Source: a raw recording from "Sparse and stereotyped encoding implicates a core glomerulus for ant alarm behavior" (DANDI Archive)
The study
The authors image odour-evoked calcium responses in the antennal lobe, the brain's first smell centre, of living clonal raider ants (Ooceraea biroi). They ask how alarm pheromones are represented across its glomeruli, and how alike this is between individuals. Ants receive alarm pheromones, general odorants or paraffin oil (negative control).

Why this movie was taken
It is one of many recordings, from the general odorant set. A 60-day-old transgenic worker expresses GCaMP6s in olfactory sensory neurons, whose axons end in the glomeruli; brightness rises with calcium. 48% ethylpyrazine is given from 2.3 to 7.3 s. Right antennal lobe, two-photon; up is lateral, right anterior, though the picture may be rotated or mirrored. Left: fluorescence, with dim planes brightened. Right: rise over the first two volumes, black 0% or less to white +154%; falls are not shown. Both are maximum projections of 8 of 33 planes (35-140 µm deep, 15 µm apart), so depth is lost. Sideways movement was corrected per plane; depth drift and bleaching were not, and movement or drift can cause speckle, patches or bright edges at right. 40 volumes, about 1.2 s apart, 0 to 47.18 s; 0.385 µm per pixel. The recording was not selected for its content and may be uneventful.

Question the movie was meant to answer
Does calcium in the antennal lobe change around the ethylpyrazine presentation, and if so where, when and for how long?

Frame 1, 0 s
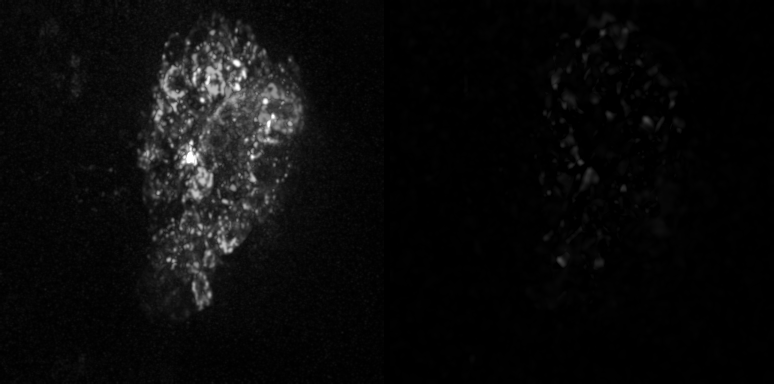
The right antennal lobe is at rest, about two seconds before ethylpyrazine arrives. Olfactory sensory neurons in the antenna send their axons here. In insects, neurons sharing an odorant receptor generally converge on the same glomerulus, and clonal raider ants have roughly 500 glomeruli. When an odorant opens the receptor channels, the neurons fire, calcium enters their axon terminals, and transmitter passes the signal to projection neurons and local interneurons. Only the sensory axons carry GCaMP6s, so this movie reports the lobe's input, not its processed output.

At baseline, the labelled axons pack the lobe and outline several glomeruli as rings, clearest toward the lateral end and in one elongated glomerulus near the medial end. The rings suggest that terminals are concentrated in glomerular rims. The brightest puncta need not be active: they may be dense varicosities, accumulated sensor or autofluorescence.

The rise map holds only faint, scattered patches, and no whole glomerulus stands out. Because this volume is part of its own baseline, these patches probably reflect noise or slight movement, though weak spontaneous firing is possible. The test is whether ethylpyrazine, given here as a general odorant, recruits a few glomeruli or many, and how long their calcium stays raised.

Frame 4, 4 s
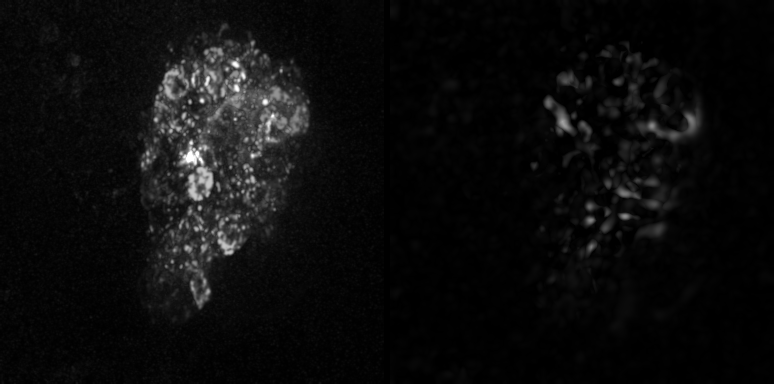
Ethylpyrazine has been on for just over a second, and the sensory axons show no clear response confined to whole glomeruli yet. At 2 s, in the volume taken just as the odour was switched on, the rise map held only weak patches. By 4 s it has strengthened at several places: a crescent along the anterior border of a large anterolateral glomerulus, a streak at the posterolateral margin, and short parallel streaks in the anterior-medial half.

Calcium entry could begin this quickly, and because terminals seem concentrated in glomerular rims, a true response might look ring-like. But the crescent follows one side of its glomerulus and the streaks share an orientation, as expected if the brain shifted slightly and bright rims moved onto dimmer tissue. The ant may have moved, perhaps in reaction to the odour. A central glomerulus also looked brighter by 1 s, before any odour, so depth shifts probably contribute. A real response should fill the same glomeruli in the next volumes.

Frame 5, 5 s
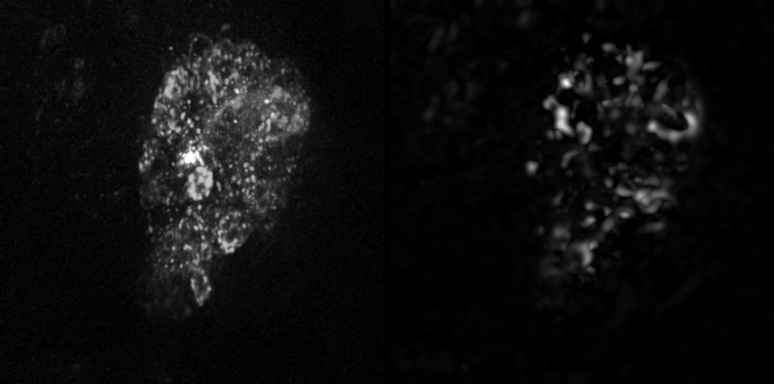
The sensory axons are about 2.5 seconds into the ethylpyrazine pulse, and a glomerular calcium response still cannot be separated from the brain moving. The anterolateral crescent persists without filling its glomerulus, while the posterolateral streak strengthens and joins neighbouring patches. New rises appear at the posterior margin, in the anterior-medial half and further medially.

Sustained calcium entry could produce this growth during the odour. However, the resting anatomy changes too: the posterolateral ring and the rings inside the anterolateral glomerulus lose definition, bright lateral puncta fade, and faint arcs appear at the lateral edge. Weakly fluorescent tissue outside the lobe, posterior to it, also brightens. Calcium in these axons would not readily explain all of that, so the lobe has probably shifted in depth, bringing different terminals into the imaged planes.

Persistence alone is therefore a weaker test than I suggested at 4 s, because a lasting shift would persist too. Decay after odour offset, with the anatomy steady, would be more convincing.

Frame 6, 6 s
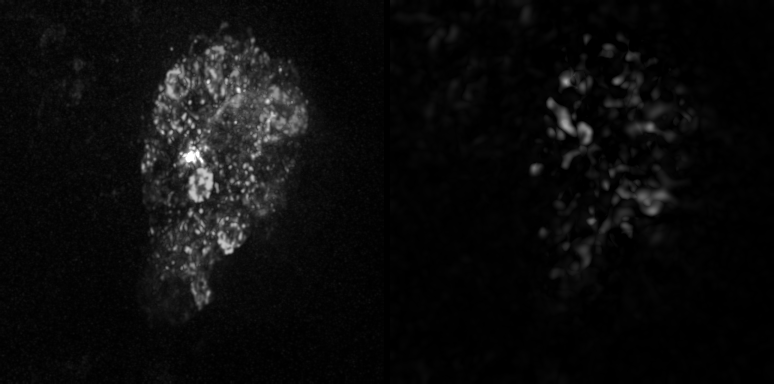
With ethylpyrazine still on, the lobe appears to be settling back toward its earlier depth, and much of the apparent rise goes with it. The crescent at the anterolateral glomerulus, among the strongest signals at 5 s, is nearly gone one volume later, while the posterolateral ring and a neighbouring lateral ring regain their outlines. Calcium could fall during a pulse if the receptor neurons adapted, but GCaMP6s releases calcium slowly, so such a complete loss alongside returning anatomy is better explained by tissue moving back.

Not everything reverses. The posterolateral streak dims but stays, a small curl just medial to it holds, and the patch in the anterior-medial half persists. These could be sensory terminals still receiving odour-driven spikes, or places where the shift has not fully undone itself. None fills a clear glomerulus, so they remain candidates only. The odour ends in about a second, and whether they then decay will help tell which.

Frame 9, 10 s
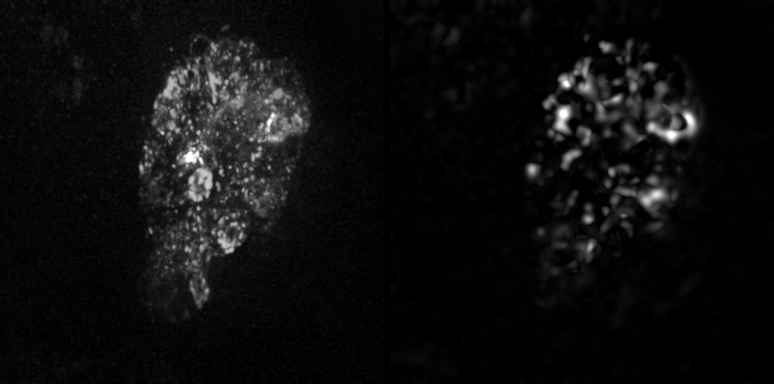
The odour ends at 7.3 s, and a calcium response now probably emerges in two anterior glomeruli while the lobe is also displaced. The return toward the earlier depth at 6 s was brief: by 7 s the anterolateral crescent reappears, then strengthens through 8 and 10 s into a U. The posterolateral streak also grows, weaker rises spread through much of the lateral half, the posterolateral ring loses definition and an arc reappears at the lateral edge. Depth drift explains most of that.

It does not explain everything. At 8 s the lobe lies almost exactly as it did at 5 s, with the same displaced anatomy, yet the core of the anterolateral glomerulus is about a fifth brighter and the anterior-medial patch nearly a third brighter, more than anywhere else in the lobe. A bright streak along the medial side of that core, clearer from 7 s, brightens again by 10 s. Calcium entering their sensory terminals is the likelier cause. A start near odour offset is late, but odour delivery and GCaMP6s are slow, and an earlier study of these ants treated the first five volumes as preceding most responses (PMC11265976).

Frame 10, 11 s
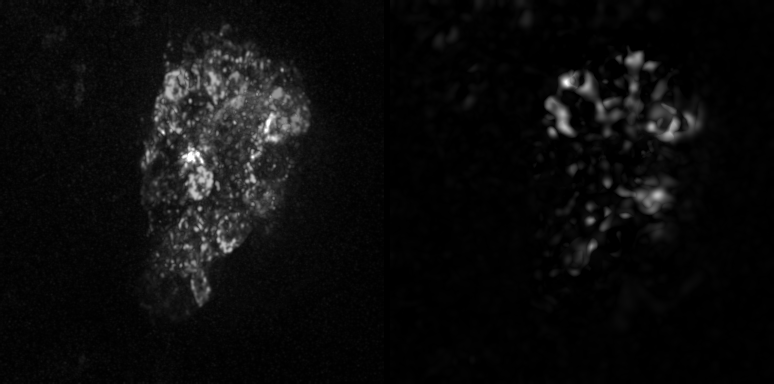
Nearly four seconds after odour offset, much of the apparent rise in the sensory axons collapses within one volume, together with another change in anatomy. The posterolateral ring is outlined again and the arc at the lateral edge fades, as at 6 s, so the lobe has probably moved partway back in depth. The scattered rises through the posterior and central lobe fade, too quickly and patchily for GCaMP6s decay alone to be a convincing explanation.

The two anterior glomeruli are less affected. The anterolateral U dims, as a displaced rim would, but the streak in the core of that glomerulus stays clearly brighter than it was at 6 s. The anterior-medial patch stays bright while much around it fades. Calcium probably remains raised in the terminals of both, although the puncta near the anterior-medial patch have also rearranged.

The posterolateral rises reorganise into curved bands, one around the restored ring, and there bright rims sliding into an imaged plane remain the simpler explanation.

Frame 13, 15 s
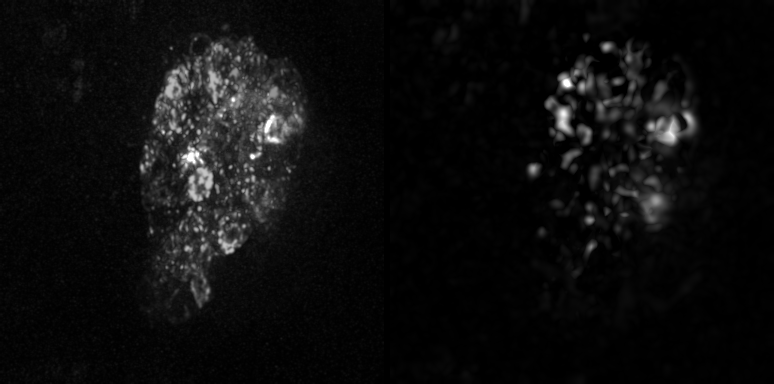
At 12 s the lobe returns closer to its resting depth and what is left exposes the probable response: two anterior glomeruli still carry raised calcium nearly five seconds after ethylpyrazine ended. Apparent rises fall away across most of the lobe while the posterolateral ring stays outlined, leaving the core of the anterolateral glomerulus and a compact anterior-medial patch among the few strong rises. The anterolateral core is as bright as at any time so far, about half brighter than at 2 to 6 s, so it has kept rising while the displacement shrank. A shifted rim should have done the opposite.

At 13 s rises jump back across much of the lobe, just as the posterolateral ring breaks up and the arc reappears at the lateral edge, and both hold at 15 s. The repeated pairing with changed anatomy favours another depth shift for these.

The anterior-medial patch varies modestly with each shift, and part of the anterolateral rise, the outer crescent beyond a dark gap, comes and goes with displacement. The inner core brightens further by 15 s. Lingering odour at the receptors or slow calcium clearance could keep these terminals bright.

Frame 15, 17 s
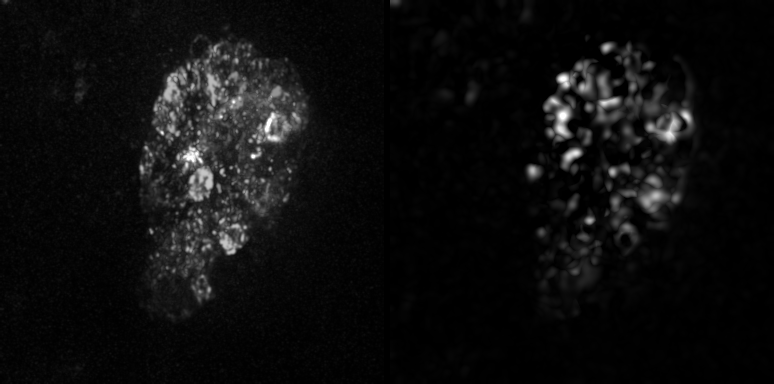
The lobe probably continues to move in depth, and the change now extends to its medial half, nearly ten seconds after ethylpyrazine ended. The elongated medial glomerulus becomes shorter and more compact by 17 s, while a rounded glomerulus between it and the centre loses its open-ring appearance. A closed ring of apparent rise develops around the rounded glomerulus's dark core, and faint patches spread toward the medial end. Calcium in rim terminals could make such a ring, but not reshape the neighbouring glomerulus. A thin rise along the lobe's anterior border also fits tissue displacement better than firing.

Over this moving background, the two anterior glomeruli that stood out at 12 s stay bright. The anterolateral rise dims slightly, mostly in its anterior crescent, while its core holds, and the anterior-medial patch remains strong but breaks into lobes as the tissue shifts. Their sensory terminals probably still hold raised calcium. The posterolateral rises persist too, but they were weak at 12 s with the anatomy restored, so they are better explained by displacement.

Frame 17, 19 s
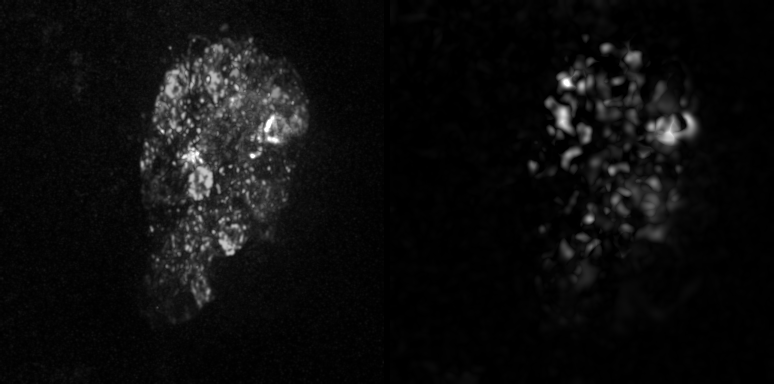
The lobe probably moves partway back toward its earlier depth, eleven to twelve seconds after ethylpyrazine ended, and much of the apparent calcium rise goes with it. The elongated medial glomerulus lengthens again by 18 s, and at 19 s the posterolateral ring is outlined once more. By then the closed ring around the rounded glomerulus and the thin anterior-border rise have nearly vanished, and the central lateral rises have weakened. The loss of that closed ring as its neighbour regains its shape supports displacement over calcium in rim terminals.

The anterior-medial patch dims over both volumes and breaks into small pieces. Its signal is shallow enough that a shift alone could do this, so the dimming does not show that its calcium has cleared.

The anterolateral glomerulus behaves differently: its U brightens sharply at 18 s, then eases, while the core inside it stays strong through both volumes. The outer U, beside its dark gap, is probably a displaced rim. The core has now outlasted several changes of depth, which fits calcium held in its sensory terminals.

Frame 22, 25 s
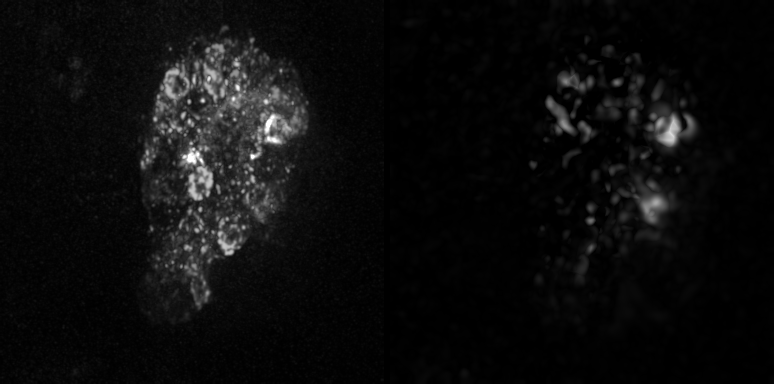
The lobe probably holds a displaced depth until about 24 s, then moves much of the way back by 25 s, nearly eighteen seconds after ethylpyrazine ended, again leaving two anterior glomeruli lit. From 21 to 23 s the rounded glomerulus between the centre and medial end loses its open ring, and a wedge of apparent rise appears beside it with a diffuse patch further medially. The wedge gives way to a partial ring at 24 s, which is gone at 25 s as that glomerulus regains its open outline and the posterolateral ring sharpens. Rises fade together across much of the lobe within one volume, faster than GCaMP6s decay would readily allow.

The anterolateral core persists and the anterior-medial patch condenses and brightens. Compared with 4 s, when the lobe lay at a very similar depth, both are now more than half again as bright, while the rest of the lobe is about unchanged or slightly dimmer. Depth alone cannot readily do that. Their sensory axons therefore probably still hold calcium raised since about the end of the odour pulse, and the wedge and partial ring were displaced tissue.

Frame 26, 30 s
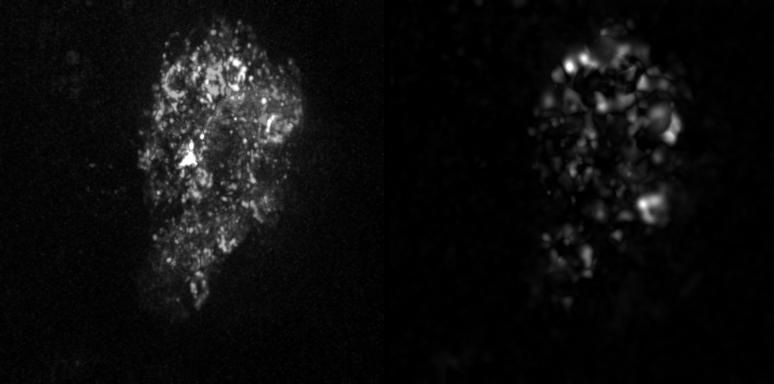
The lobe stays near its restored depth until 28 s, then moves in two steps, with a large displacement at 30 s, nearly 23 seconds after ethylpyrazine ended. Through 28 s the posterolateral ring is intact and the rises around it weaken; by 29 s they have mostly disappeared and the anatomy is close to rest. What remains is chiefly the anterolateral core and the anterior-medial patch, each roughly half brighter than before the odour, plus a new patch near the medial end. With so little displacement, sustained calcium in the sensory terminals of those two anterior glomeruli is the best reading.

At 30 s the posterolateral ring opens, the rounded glomerulus breaks up, and even the central glomerulus that barely changed during earlier shifts loses its compact outline. Bright rises line the lateral margin in the same volume. Late firing cannot be excluded, but calcium in sensory axons would not redraw so many glomeruli at once.

The anterolateral rise narrows at 30 s, yet the bright streak in its core is still there, so this is a change of view rather than a loss. The anterior-medial patch dips at 27 s, returns by 28 s and strengthens into lobes, a flicker that depth shifts probably impose on a lasting signal.

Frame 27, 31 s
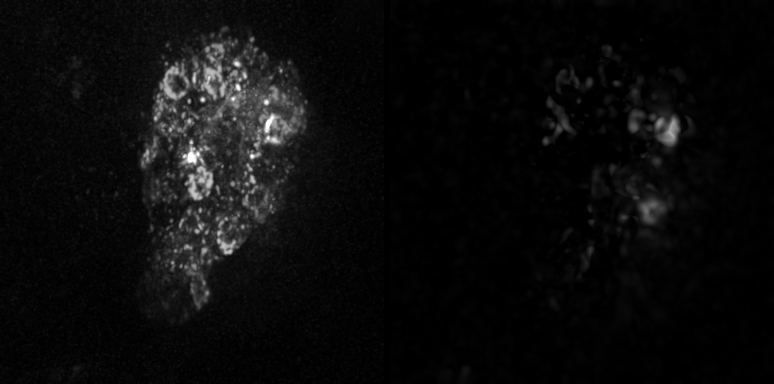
The lobe snaps back toward its earlier depth within one volume, about 24 seconds after ethylpyrazine ended, so the large excursion at 30 s was brief. The posterolateral ring closes, the central glomerulus becomes compact again, and the rounded glomerulus nearer the medial end regains its open outline. With the anatomy restored, the bright lateral-margin rises and most scattered patches vanish together. GCaMP6s in sensory axons would not be expected to lose a strong calcium signal this completely in 1.2 s, so those rises were probably displaced tissue.

The restored anatomy also makes a fair comparison with 1 s, before the odour. The anterolateral core, a compact patch split by a dark notch, is about 55% brighter than it was then, and the anterior-medial glomerulus, now a diffuse ring, about 40% brighter, while most of the lobe is unchanged or slightly bleached. Raised calcium in those two sets of sensory terminals explains this better than a rim shifted since baseline. Faint curved bands around the posterolateral ring suggest that the return is not quite complete.

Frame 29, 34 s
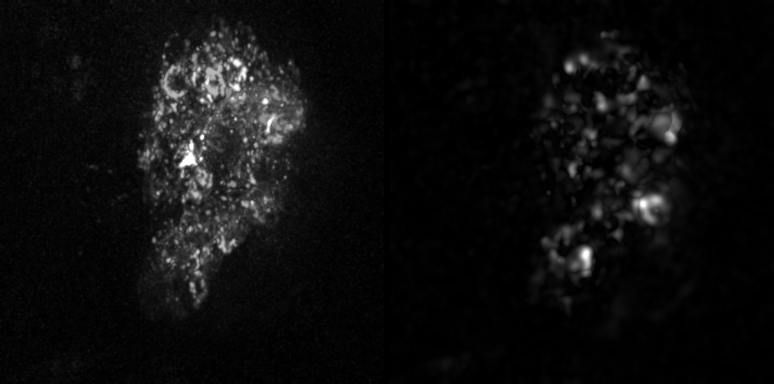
The lobe holds near its restored depth until 33 s, then probably makes another large displacement by 34 s, about 27 seconds after ethylpyrazine ended. In that one volume the central glomerulus dims and fragments, the rounded glomerulus nearer the medial end collapses into an irregular streak, and the posterolateral ring opens into a crescent. Apparent rises scatter through the lateral half and a bright patch appears near the medial end, while the curved bands around the posterolateral ring vanish. Late firing could raise calcium in some sensory axons, but would not dismantle several glomeruli together.

At 33 s, with the anatomy steady, the anterolateral core and the anterior-medial patch are still about 60% and 50% brighter than before the odour, so their terminals probably remain loaded with calcium. At 34 s the anterior-medial patch brightens into a thick, broken ring, a step that cannot be separated from the shift. The anterolateral rise survives and its dark notch fills in, while the streak in its core stays visible, so the view of the glomerulus changes more than its calcium.

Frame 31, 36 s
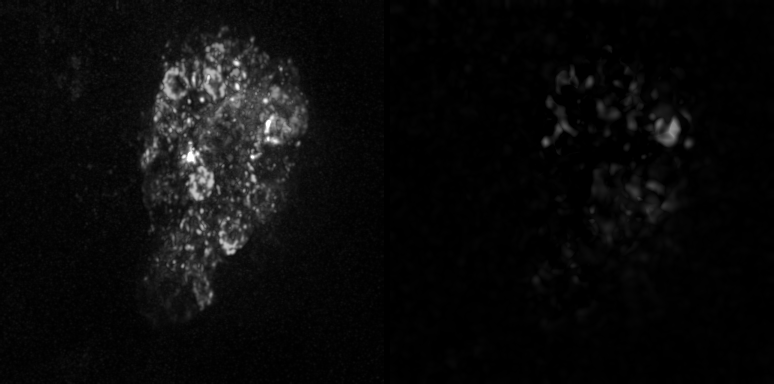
The lobe probably stays displaced through 35 s, then moves most of the way back by 36 s, about 29 seconds after ethylpyrazine ended. At 35 s the anatomy is still disrupted, and apparent rises spread along the lateral margin and around the fragmented central glomerulus. One volume later the central glomerulus is compact, the rounded glomerulus nearer the medial end has its open ring again, and the posterolateral ring closes, while most rises collapse together.

The anterior-medial broken ring and the patch near the medial end, both bright for two volumes, shrink to faint remnants in that single step. GCaMP6s in sensory axons would be unlikely to clear so fast, so displaced terminals had probably added much to both signals. Only a small excess is left at the anterior-medial site. The anterolateral rise again survives, its dark notch returning. With the anatomy matching 1 s closely, its core is still more than 40% brighter than before the odour although the lobe as a whole has dimmed, which supports calcium still raised in its terminals.

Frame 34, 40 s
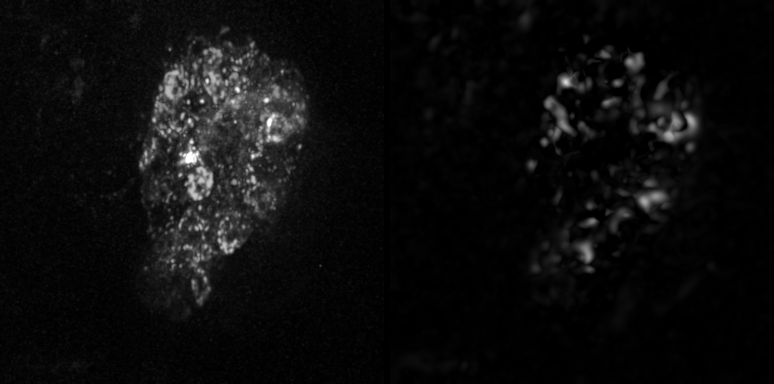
The lobe probably drifts away from its restored depth again, this time progressively rather than in one jump, more than 30 seconds after ethylpyrazine ended. At 38 s most glomerular outlines still resemble those at 36 s, yet apparent rises already strengthen at the posterolateral margin and in the anterior-medial half. By 40 s the posterolateral ring's open centre has filled in, and a focal rise sits there. The central glomerulus stays compact, so this excursion is milder than those at 30 and 34 s. Weak rises outside the lobe by 40 s also favour movement.

The anterior-medial patch and a smaller patch nearer the medial end are bright at 38 s, weak at 39 s and bright again at 40 s. Such shared flicker is faster than GCaMP6s decay would readily allow, so depth is changing how much of them is seen.

The anterolateral rise gains a crescent along its anterior border, separated from its core by a dark gap. The crescent recalls the early one at 5 s and is probably a displaced rim. The core is different: at 40 s it is about 45% brighter than at 5 s, when the lobe was similarly displaced, so its terminals probably still hold raised calcium.

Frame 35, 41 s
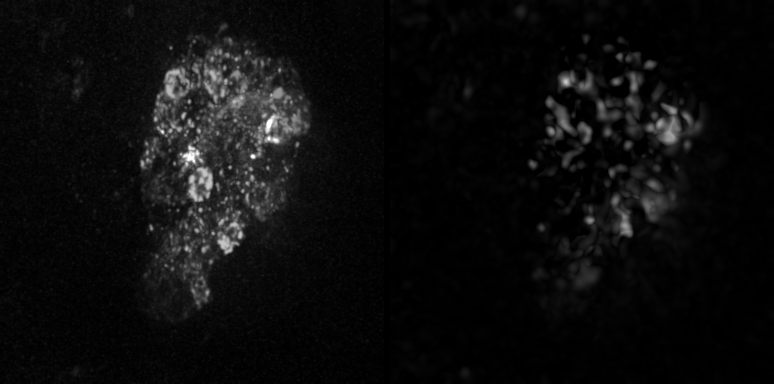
The lobe probably moves further from its restored depth, about 34 seconds after ethylpyrazine ended, and the drift seen at 40 s now reaches the medial half. The rounded glomerulus between the centre and medial end loses its open ring and becomes a lobed clump, while the elongated medial glomerulus loses its clear open outline. The central glomerulus stays compact, so this remains milder than the excursions at 30 and 34 s.

Apparent rises become more numerous through the lateral half and centre, and a new one appears beside the altered rounded glomerulus. Meanwhile the anterior-medial patch and the one nearer the medial end dim and become diffuse. Late calcium entry into sensory axons could raise some sites, but opposite changes alongside redrawn anatomy favour different terminals entering the imaged planes.

The anterolateral crescent thins and breaks up within one volume while the core stays bright. That supports a displaced rim for the crescent and raised calcium, outlasting the odour, for the core.

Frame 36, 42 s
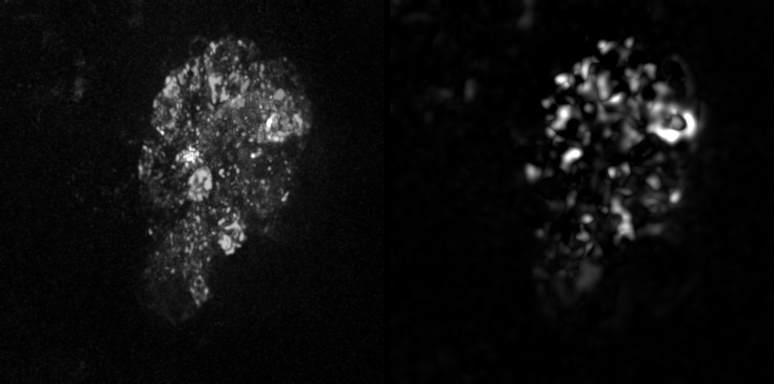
The lobe probably shifts further in depth within one volume, about 35 seconds after ethylpyrazine ended, extending the drift that began near 38 s. The posterolateral ring breaks into irregular patches, and the elongated medial glomerulus becomes more compact. The rounded glomerulus stays a lobed clump with a stronger rise beside it. The central glomerulus remains compact, but a bright rise appears beside the dense puncta just lateral to it as their star-like cluster changes shape.

The anterolateral glomerulus gives the strongest apparent rise so far: a thick horseshoe along its anterior and medial sides. New lobed material appears in its anterior part, and a thin arc marks the lobe's anterolateral border, as a displaced edge would. The horseshoe is therefore probably a displaced rim added to calcium that was already raised in the core, rather than a late burst in its sensory axons, which would not redraw the other glomeruli. The anterior-medial patch meanwhile fragments and its fluorescence falls back almost to its level before the odour; a different depth or calcium clearing could both do that.

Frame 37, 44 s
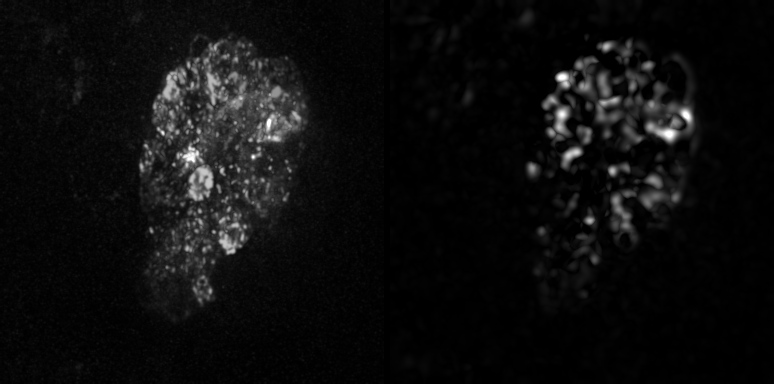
The lobe probably remains displaced but samples a slightly different depth, about 36 seconds after ethylpyrazine ended. The anterolateral horseshoe dims and thins within one volume, while the lobed material that had appeared inside its glomerulus recedes and leaves a bright streak. Falling calcium in its sensory axons could contribute to a partial loss like this, but the altered outline and the stronger arc along the lobe's anterolateral border favour a moving rim.

The medial half shifts too. The rounded glomerulus regains a rounder outline, the elongated medial glomerulus opens slightly, and the rise beside the rounded one becomes a faint partial ring around a dark core. Similar rings accompanied displacement at 17 and 24 s, so this is probably a recurring depth effect rather than renewed firing.

The anterior-medial rises merge into a broader, duller patch, while many posterolateral rises persist around the still-broken ring. The central glomerulus stays compact, so the excursion remains moderate.

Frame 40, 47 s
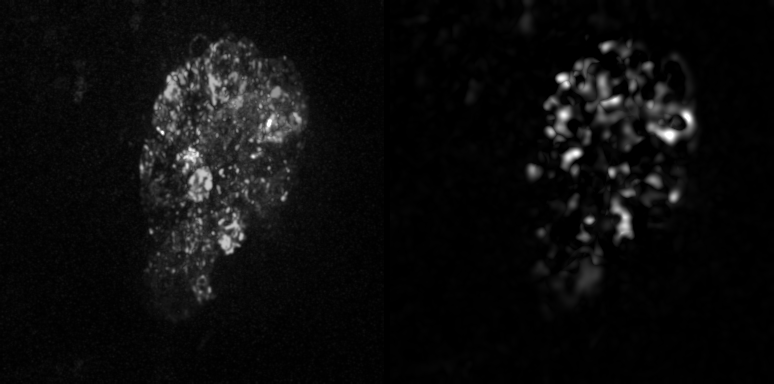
The lobe probably shuttles between depths until the recording ends, almost 40 seconds after ethylpyrazine stopped. The anterolateral horseshoe brightens sharply at 45 s, falls below its 44 s level at 46 s and partly recovers at 47 s. At 46 s the rounded glomerulus regains its open ring while the rise beside it nearly vanishes; one volume later it is a lobed clump again and a strong wedge of apparent rise returns. GCaMP6s would not readily clear so fast, nor would firing reshape a glomerulus.

At 46 s the lobe lies much as it did at 5 s. The anterolateral core is still nearly 30% brighter than then, but about a quarter dimmer than in a similar volume at 15 s, so its calcium has probably begun to fall. The anterior-medial site shows no excess left.

Across the movie, those two glomeruli are the only places that stay clearly brighter when volumes of matching anatomy are compared. Their rise begins around the end of the pulse and lasts tens of seconds, so it is probably the response to ethylpyrazine. Weak or brief responses elsewhere could be hidden by movement.

